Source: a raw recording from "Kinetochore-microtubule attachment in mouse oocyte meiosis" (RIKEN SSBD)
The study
The authors ask how the stability of attachments between kinetochores and spindle microtubules is controlled in space and time during meiosis I in mouse oocytes, looking at Aurora B/C kinases and the phosphatase PP2A.

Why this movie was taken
It is one of several recordings in which a PP2A regulatory subunit (B56, B55 or PR72) is fused to three mEGFPs and filmed in an oocyte, apparently to compare where the subunits are located over time. Here the subunit is B56, by the file and folder names. No drug, mutation or stimulus is recorded. Left: fluorescence, a maximum projection of 17 planes 1.5 µm apart; green is 3mEGFP-B56, magenta is H2B-mCherry (chromosomes). Right: transmitted light, middle plane only. 66 frames about 15 min apart, 0 to 976 min; field 30 µm, 0.068 µm per pixel. The stage at time 0 is not recorded. Whole-field jumps are probably the microscope re-centring. Images are smoothed, gamma 0.8, with fixed contrast per channel for this movie; weak signal may be mostly background, and bleaching is uncorrected. Depth is lost in the projection.

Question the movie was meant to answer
Where is B56 in the oocyte relative to the chromosomes, and does its location or intensity change over time?

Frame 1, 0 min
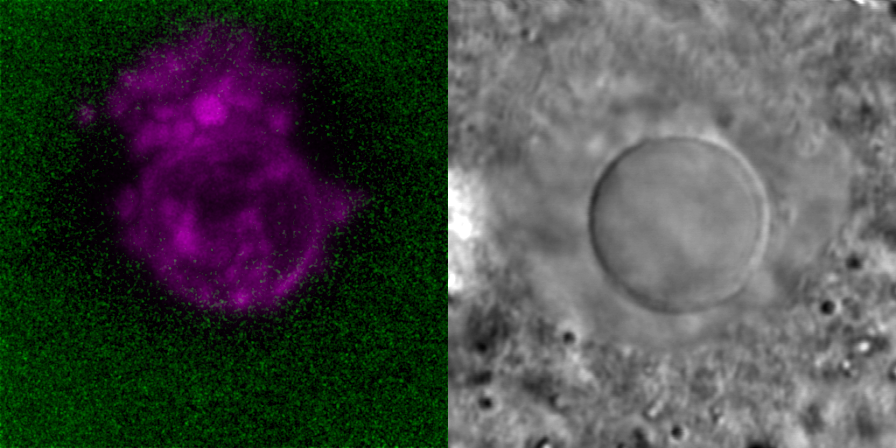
The oocyte is still in prophase I arrest, with its nucleus, the germinal vesicle, apparently intact. In transmitted light a smooth sphere about 12 µm across, the large compact nucleolus typical of mouse oocytes, sits in clear nucleoplasm bordered by granular cytoplasm. H2B-mCherry shows chromatin wrapped around this nucleolus and spreading to one side as diffuse clumps, with brighter spots that are probably heterochromatin. No separate condensed bivalents can be made out.

On resumption of meiosis, Cdk1 activity normally rises, the envelope breaks down, chromosomes condense and a spindle assembles without centrosomes. Kinetochores must then attach to microtubules so that homologous chromosomes separate. Aurora B/C phosphorylates kinetochore proteins and loosens attachments; PP2A can oppose this, and its regulatory subunit directs where the phosphatase acts. In other cells, B56 is recruited to kinetochores through BubR1 and to centromeres through shugoshin.

Here 3mEGFP-B56 gives a faint, grainy signal in the cytoplasm and is lower in the nuclear region, which suggests that most of it is kept out of the nucleus, although so weak a signal is partly noise. No enrichment on chromatin is visible. The recording can test whether B56 gathers at the chromosomes once the envelope barrier is gone, and when.

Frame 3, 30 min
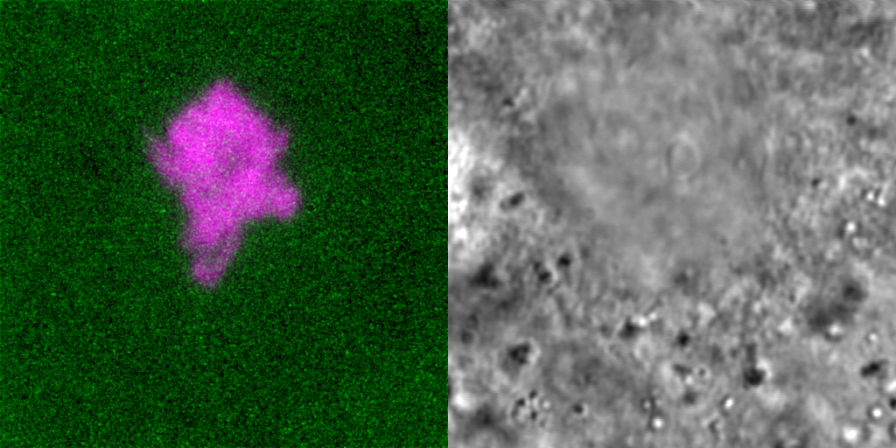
The oocyte has resumed meiosis: its germinal vesicle broke down and its chromatin condensed within 30 min, as expected when Cdk1 activity rises. By 15 min, 3mEGFP-B56 had flooded the former nuclear region and was over twice as bright there as in the cytoplasm, so the envelope was no longer keeping it out. By 30 min the excess has shrunk to roughly 15%, although the region is still free of large organelles. Exclusion of organelles alone therefore cannot explain the 15 min peak; transient import or retention of B56 as the envelope failed, followed by mixing, is more likely but not shown.

The nucleolus was shrunken and faint at 15 min and has now disassembled, leaving at most a ring about 2 µm wide. Without it, the chromatin draws together into one bright, irregular mass about 14 µm long, with short projections that are probably condensing bivalents. Compaction concentrates H2B-mCherry, but newly incorporated histone could also brighten it.

B56 now has access to the chromosomes, yet forms no distinct kinetochore-like foci. Pale specks over the mass are too weak to show recruitment.

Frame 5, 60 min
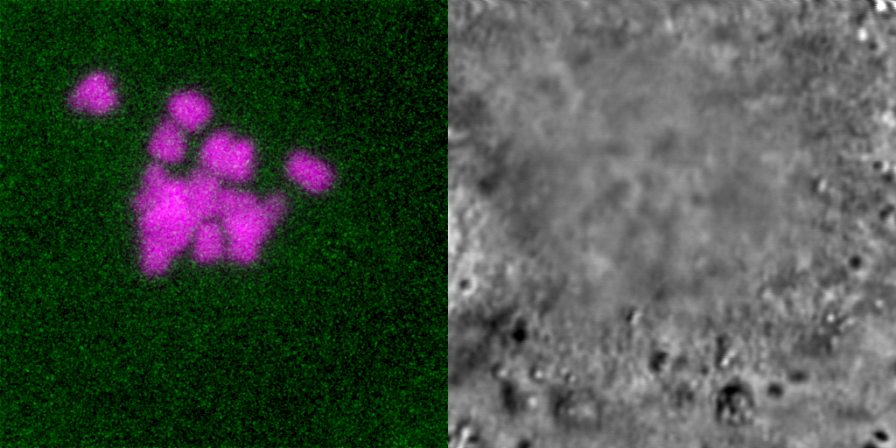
The oocyte is individualising its chromosomes. The condensed mass of 30 min releases one clear outlier by 45 min, and by 60 min about five compact bodies, each 2.5 to 4 µm across, stand apart from a still-clumped group. Their size suits bivalents, of which a mouse oocyte has 20; the rest overlap in projection or remain packed together. Continued condensation, probably by condensin, would sharpen the boundaries. The outward scatter, up to about 10 µm from the clump, suggests pushing or pulling by microtubules growing from acentrosomal organising centres, but no spindle is labelled here. The last nucleolar ring has gone, while larger organelles still lie around the former nuclear region.

3mEGFP-B56 remains diffuse: the pale specks over chromosomes resemble background noise, so no kinetochore or centromere recruitment is evident. Its overall signal falls mainly between 45 and 60 min, but the transmitted light dims in the same step, so most of the fall is probably weaker illumination rather than loss of B56.

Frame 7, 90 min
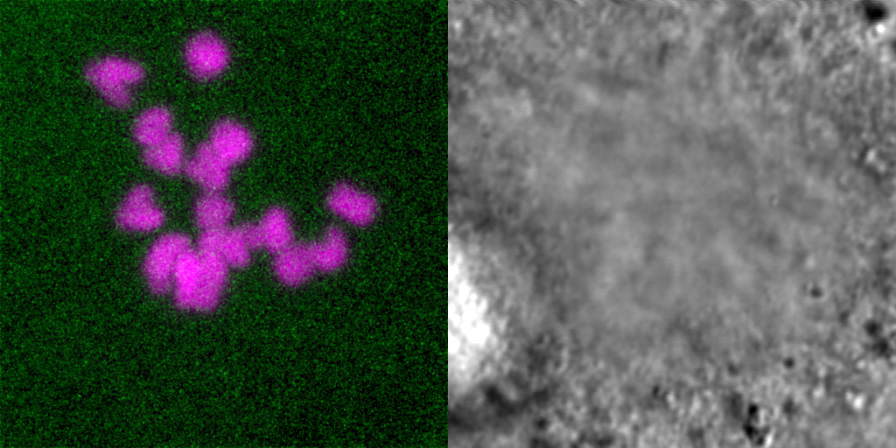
The oocyte continues to individualise its bivalents and spreads them apart, the pattern expected of early prometaphase I. The clump first splits into sub-groups by 75 min; by 90 min it has loosened into chains and single bodies, so a dozen or more units can be distinguished over about 20 µm, still fewer than 20 because some overlap. Several look two-lobed or heart-shaped, suggesting homologues joined by chiasmata, although two overlapping bivalents could look the same.

Neighbours separate by only a few micrometres per 15 min. This slow dispersal fits microtubules pushing the chromosomes outward: in other mouse oocyte studies, bivalents move to the surface of a growing microtubule ball before forming a belt. No microtubules are labelled here, and no belt or plate has formed.

3mEGFP-B56 stays diffuse, without foci above background on the newly exposed chromosomes. Its overall level has not clearly fallen further since 60 min, so this interval gives no sign of B56 loss.

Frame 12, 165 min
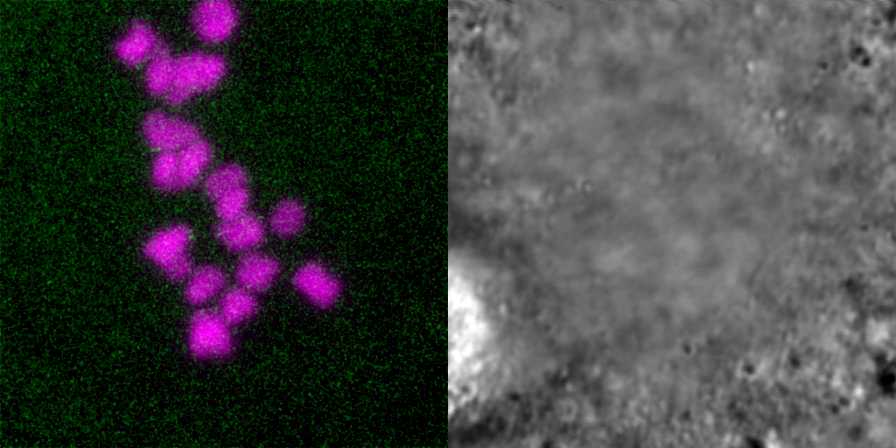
The oocyte is gathering its bivalents into a long, narrow band, probably an early prometaphase belt seen partly edge-on. At 90 min they covered about 20 by 19 µm. The side arm has since drawn in as the array stretched to at least 24 µm, with one bivalent now cut by the field edge. Between 105 and 150 min, individual bivalents moved into the gap between the two main groups. This slow, few-micrometre reshuffling suggests sliding along microtubules and chromosome-arm pushing by kinesins, which in other mouse oocyte studies builds the belt before stable biorientation. No spindle is labelled, though large organelles remain excluded from the surrounding zone. Homologues show no sign of separating.

Diffuse 3mEGFP-B56 changes little until 150 min. Its abrupt drop by 165 min comes with darker transmitted light, so it is probably weaker illumination, not a change in B56. The first small B56 foci now stand out at bivalent edges, about ten where chance would give two. They suggest that kinetochore or centromere recruitment is starting, though each is faint.

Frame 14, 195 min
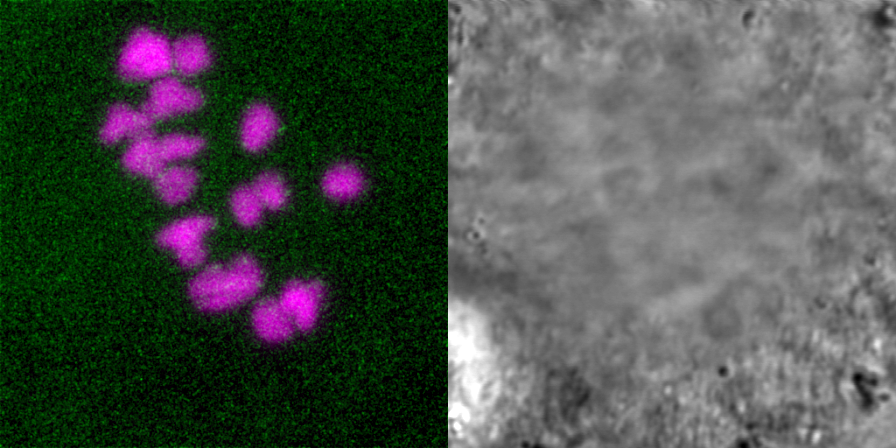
The oocyte is still repositioning its bivalents in prometaphase I, and they have not settled into a stable plate. The narrow band of 165 min has opened into a curved chain, with a few bivalents standing off its concave side. One, still beside the chain at 180 min, moved about 3 to 4 µm away by 195 min, while a heart-shaped neighbour in the chain barely moved. Such individual excursions suggest unstable or lateral attachments, with motors and microtubule turnover shifting each bivalent. The array may be an oblique ring-like belt, though bivalents on the surface of a microtubule ball could project similarly. Faint streaks across the chain in the organelle-poor zone could be spindle fibres. Homologues remain paired.

Diffuse 3mEGFP-B56 recovers by 195 min as the transmitted light brightens, so both the drop and the recovery are probably illumination. Faint foci recur at some bivalent edges, one beside an isolated bivalent, and outnumber chance detections several-fold at 180 and 195 min. This supports early, weak recruitment to kinetochores or centromeres.

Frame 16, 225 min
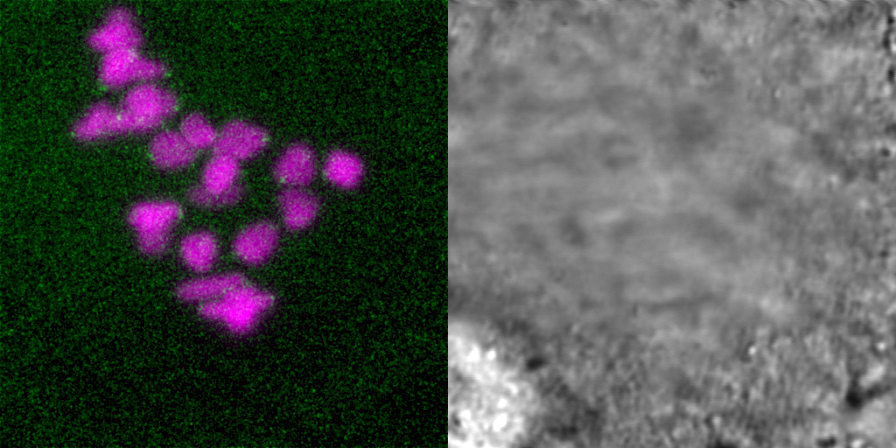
The oocyte is probably beginning to concentrate B56 at its kinetochores or centromeres. By 225 min, 3mEGFP-B56 specks lie on or at the edges of about half the bivalents, several at tapered tips, and one bivalent carries a speck on each of two opposite sides. Mouse chromosomes are telocentric, so paired homologues should hold their centromeres near opposite ends of a bivalent. The signal is still weak, but this placement is harder to dismiss as noise than the earlier specks. It could bring PP2A to where it can counter Aurora B/C; BubR1 or shugoshin may recruit it, though neither is labelled.

The bivalents are still congressing. The chain of 195 min had rearranged by 210 min, and the lower bivalents now form a loop around a clear centre, with an arm still extending away. This could be a tilted belt, or bivalents on a microtubule ball. Parallel streaks in the organelle-poor zone suggest spindle fibres. Homologues remain paired, with no plate.

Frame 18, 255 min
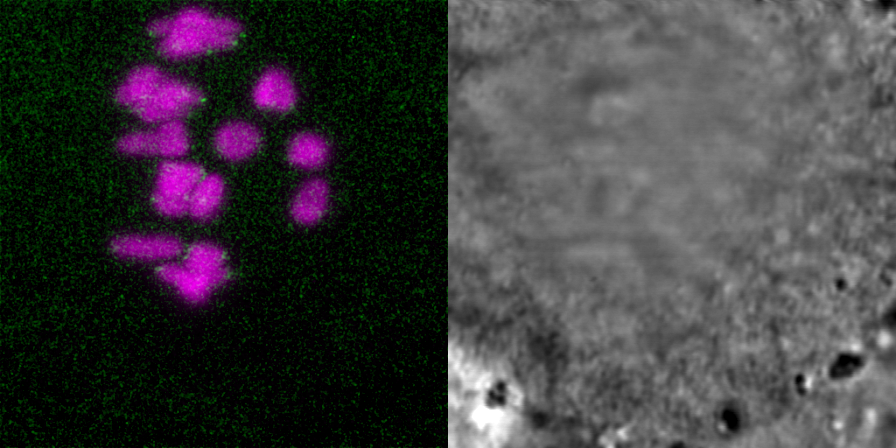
The oocyte is beginning to align its bivalents across a spindle axis, and some are probably coming under tension. The loop opened by 240 min, and most bivalents have since gathered into a column about 19 µm long, while four compact ones remain up to about 9 µm to one side. Several in the column now lie lengthwise across it, parallel to the fibre-like streaks. The slender one near the lower end, oblique at 225 min, has turned to this direction and measures roughly 5 by 2 µm. Such stretching suggests that homologous kinetochores are being pulled toward opposite poles, with chiasmata resisting. The rounder outliers may lack this tension, or be seen nearly end-on. This favours bipolar organisation over a microtubule ball, though congression is incomplete.

3mEGFP-B56 foci persist at many bivalent tips, about two dozen in all, the brightest at a tapered end. Their number and axial placement strengthen the case for B56 at kinetochores or centromeres. Diffuse signal drops by 255 min together with the transmitted light, so this dip is probably illumination.

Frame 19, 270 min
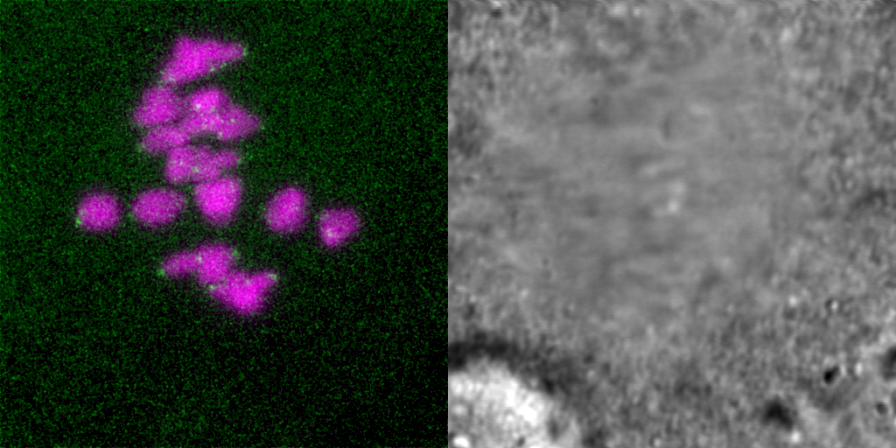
The oocyte is still exchanging bivalents between the forming plate and the spindle flanks, so few attachments seem settled. At 255 min all four outliers lay on one side of the column; now two compact bivalents lie on each side, strung over about 16 µm in line with the fibre-like streaks. Either some crossed the plate or others left it as earlier outliers joined, since 15 min steps do not preserve identities. Displacement both ways along this axis supports a bipolar spindle with motors carrying bivalents toward either pole, probably on lateral or one-sided attachments that Aurora B/C can still release. The column stays about 18 µm long, and several members remain elongated across it, consistent with tension. Homologues are still paired.

About two dozen small 3mEGFP-B56 foci mark bivalent tips, especially outward-facing ends in the lower group, and the edge of one outlier, where chance would give about one. They are as numerous as at 255 min although illumination, and with it the diffuse signal, has recovered. This favours local binding at kinetochores or centromeres, in both aligned and unaligned bivalents.

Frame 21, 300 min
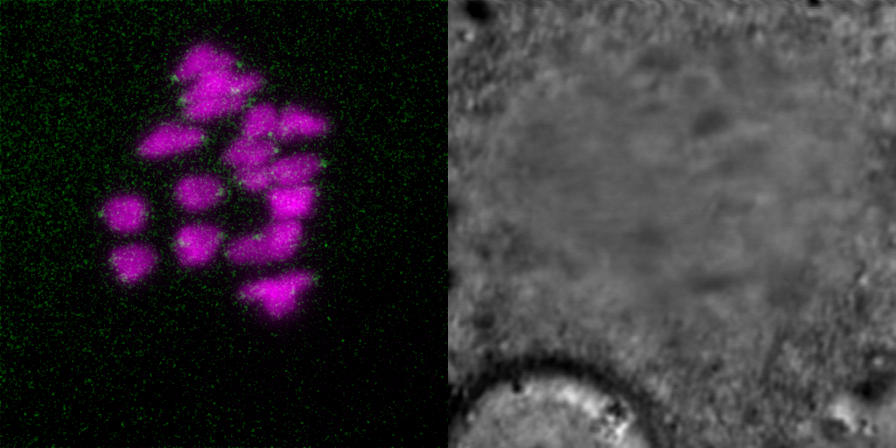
The oocyte is still congressing its bivalents, and the imbalance has shifted to one side of the spindle. At 270 min two lay on each flank. By 285 min only one remained clearly detached on one side, about 5 µm from the column, and by 300 min that flank is empty while five stand off on the other, the farthest about 10 µm out. The lone bivalent probably joined the column, perhaps as the column itself shifted toward it; individual identities remain uncertain. Such exchange fits attachments that are still being made and released. In the lower column, a thin, stretched body at 285 min is shorter and thicker by 300 min, possibly because tension relaxed or because bivalents now overlap.

3mEGFP-B56 foci persist on aligned and unaligned bivalents, including apparent spots on opposite sides of one rounded outlier, as expected for paired kinetochores or centromeres facing both poles. So B56 binding evidently does not require alignment. The sharp drop in diffuse signal coincides with darker transmitted light, favouring an imaging cause. Homologues remain paired.

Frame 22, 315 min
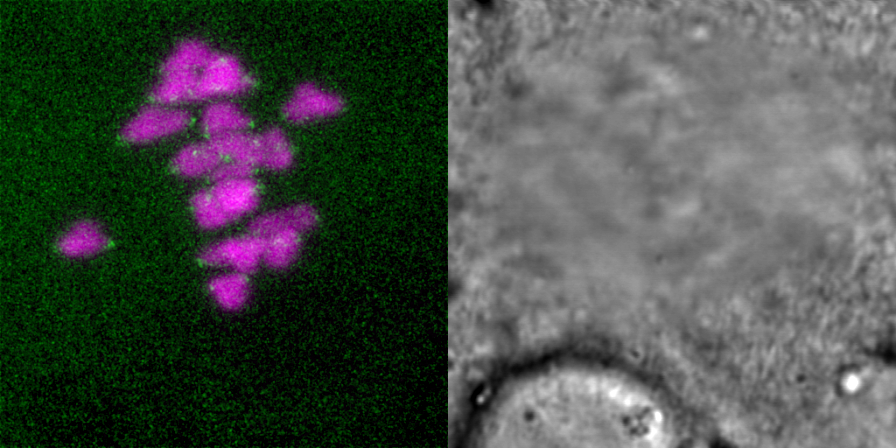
The oocyte is drawing most of its bivalents into the plate, though attachments are still not settled. Of the five that stood off one flank at 300 min, only one remains clearly detached; the rest have probably joined the column, which is about 18 µm long. The lower column also moved roughly 3 µm toward that flank relative to the upper group, so the gap closed from both sides. One bivalent on the opposite edge now stands apart, perhaps left behind by this shift. The remaining outlier lies about 9 µm from the column axis, probably held near one pole by a one-sided attachment.

3mEGFP-B56 foci are clearer. One oblong bivalent, parallel to the presumed spindle axis, carries a focus at each end, just beyond the H2B-mCherry edge, which favours kinetochores over chromosome arms. The outlier has one at its inward-facing tip. Foci persist as bivalents align, so B56 has not left with congression. Diffuse signal has risen again, and homologues remain paired.

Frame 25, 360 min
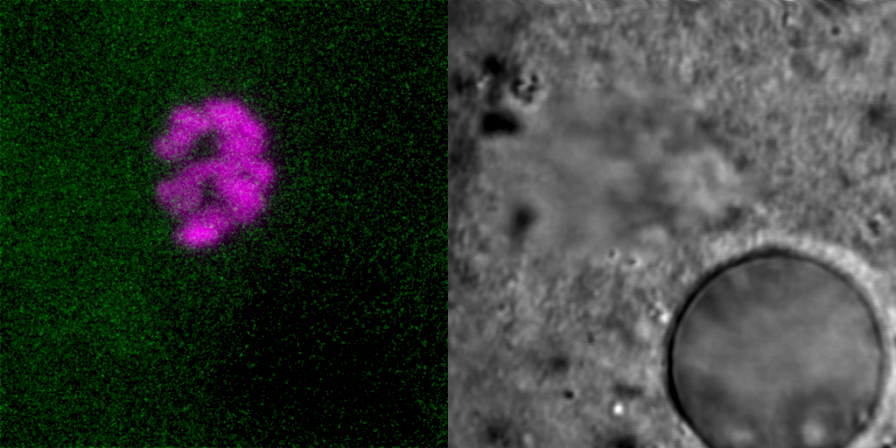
The oocyte completed most of its alignment by 330 min and entered anaphase I by 345 min. At 330 min the flank outlier had apparently joined the column, whose bivalents lay mostly lengthwise along the spindle axis with 3mEGFP-B56 foci at several ends, as expected of bioriented bivalents. By 345 min the chromosomes in view were shorter and rounder, covered about half the area and held just under half the H2B-mCherry signal of 330 min, as expected once one homologue set has left after separase cuts arm cohesin. The partner set is out of the field. One small body beside the set at 345 min has joined by 360 min, when all have packed into a horseshoe about 8 by 10 µm toward one end of the organelle-poor zone.

B56 foci vanish in one step, from about twenty at 330 min to none above background at 345 min, although diffuse signal stays similar and the chromosomes remain resolved. This suggests release from kinetochores or centromeres. At the same time, intense B56 clumps without H2B appear about 15 µm away at the field edge, lined up parallel to the chromosome set, probably on the central spindle. In another oocyte of this experiment, similar clumps lie between the separating sets. In other cells, B56 acts with KIF4A there (PMC7108865).

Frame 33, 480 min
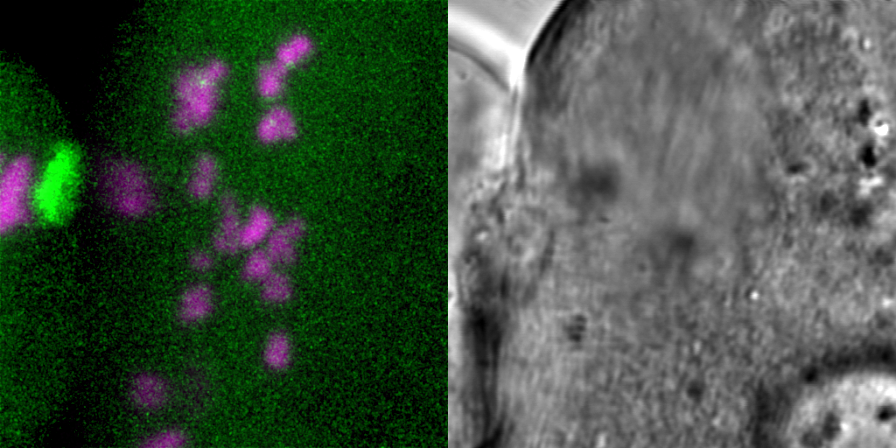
The oocyte has finished meiosis I and is probably entering prometaphase II. A polar body containing its own chromosome set lies beyond a cortical cleft, and from 451 min 3mEGFP-B56 forms an intense bar about 5 by 3 µm at the junction, probably the midbody. The clumps of 345 min were probably the same pool on the central spindle, gathered together as the furrow closed. The field did not show cytokinesis itself.

The retained chromosomes stayed packed in a compact bar until about 406 min, with no foci and slightly less B56 than the surrounding cytoplasm. They began to loosen at 421 min, and by 451 min were strung out over more than 20 µm; by 465 min they had dispersed further as small bodies, probably sister-chromatid pairs. Fibre-like streaks in the organelle-poor zone beneath the cortex suggest a second spindle is assembling and moving them. A blurred H2B patch beside the midbody could be a lagging chromosome or one at another depth.

B56 foci remain mostly absent, but specks on one or two chromosome groups at 480 min may mark renewed kinetochore or centromere binding.

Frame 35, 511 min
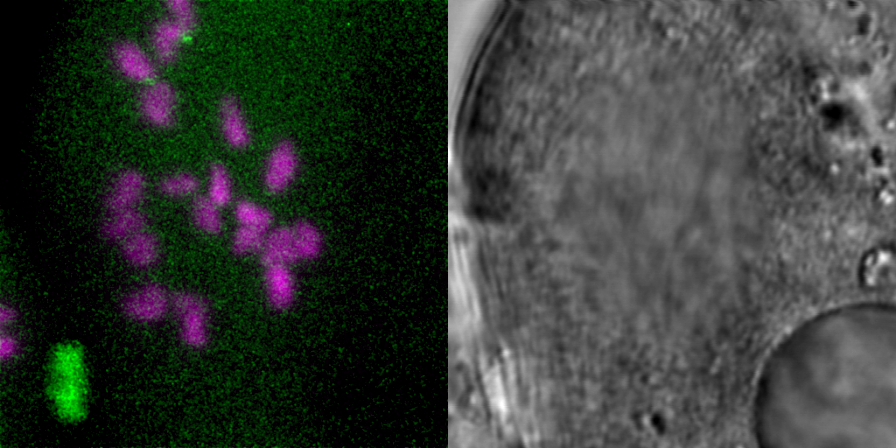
The oocyte is still scattering its chromosomes, as in prometaphase II, with no metaphase plate. The crowded groups of 480 min have loosened into about 17 distinguishable bodies spread over at least 23 µm, mostly ovals 2 to 3 µm long that are probably sister-chromatid pairs. Their long axes vary, so few appear to be under a shared spindle tension. The blurred H2B patch beside the midbody was replaced by two bodies by 496 min and lies among a small group of chromosomes now, which makes a lagging chromosome at the midbody less likely.

The chromosome array has moved about 10 µm or more along the cortex relative to the midbody, steadily over both steps. The spindle may be repositioning, or the oocyte may be rotating against its polar body.

3mEGFP-B56 remains intense at the midbody, so this pool is stably retained. Specks recur at a few chromosomes, including one between the tips of two neighbours, consistent with weak kinetochore or centromere binding, but most chromosomes lack them.

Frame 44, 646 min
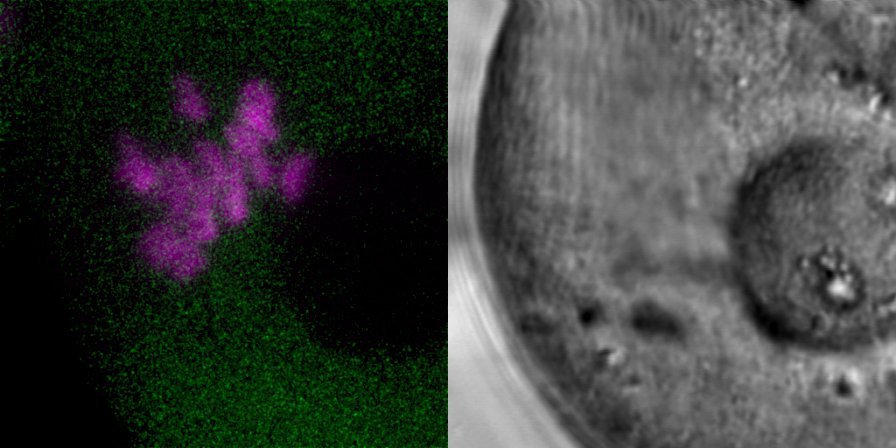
The oocyte is gathering its scattered chromosomes, probably congressing them in prometaphase II, but has not yet made a tidy metaphase plate. The array contracted from at least 23 µm to about 17 µm by 541 min. At 571 min a loose oblique band had single chromosomes standing off on either side; these had apparently joined by 601 min. One stood off again at 631 min, and by 646 min the group measures about 14 by 13 µm. This slow gathering with repeated excursions fits attachments being made and released on a second spindle. Streaks across the organelle-poor zone run roughly along the cortex, suggesting the spindle lies parallel to it, although some near the edge could be optical fringes.

3mEGFP-B56 forms no convincing foci on the gathering chromosomes, unlike during meiosis I alignment. From about 616 min, however, it is roughly a quarter brighter over the chromosomes than in nearby cytoplasm, a first hint of broad binding. The midbody pool slid to the field edge at 556 min, was back and still bright at 586 min, and showed only a dim remnant at 601 min. Since it may have moved out of depth, its later absence does not show loss. The large smooth sphere excludes B56 and is probably a vacuole or injected oil droplet.

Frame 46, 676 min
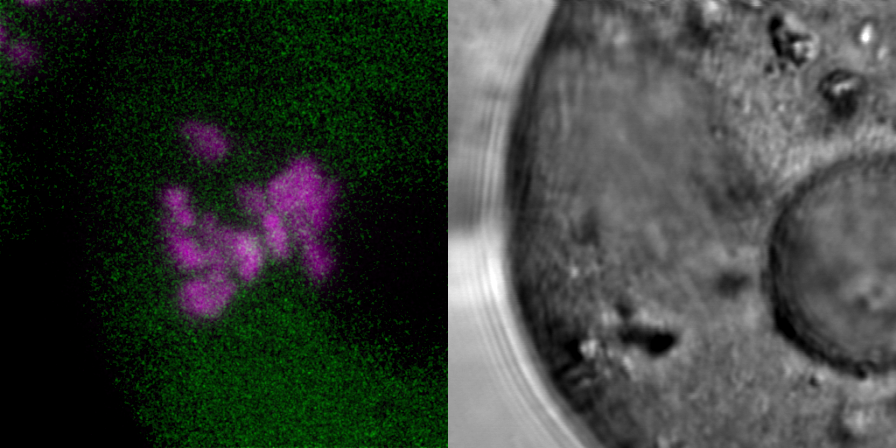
The oocyte is still reshuffling its chromosomes in what is probably prometaphase II, and the gathering of the previous half hour has not matured into a plate. The crowded cluster of 646 min briefly formed an oblique band with a side arm at 661 min, then opened by 676 min into a cup-like array, with a chain on the cortical side and a dense group nearer the vacuole. The array remains about 12 by 13 µm, so chromosomes moved within it without net congression. One has stood apart throughout, suggesting that it lacks balanced pulling from both poles; a tilted spindle could exaggerate the disorder.

3mEGFP-B56 is now about 30% brighter over the chromosomes than in nearby cytoplasm, broadly and without sharp foci. The brightest patch recurs on a central chromosome at 661 and 676 min. H2B-mCherry does not explain it, since the brighter bivalents of early prometaphase I showed no such excess. Binding along chromatin is possible; blurred kinetochore or centromere signal could look the same.

H2B-mCherry bodies beyond the cortex, with faint surrounding B56, are probably the polar body's chromosomes coming back into view.

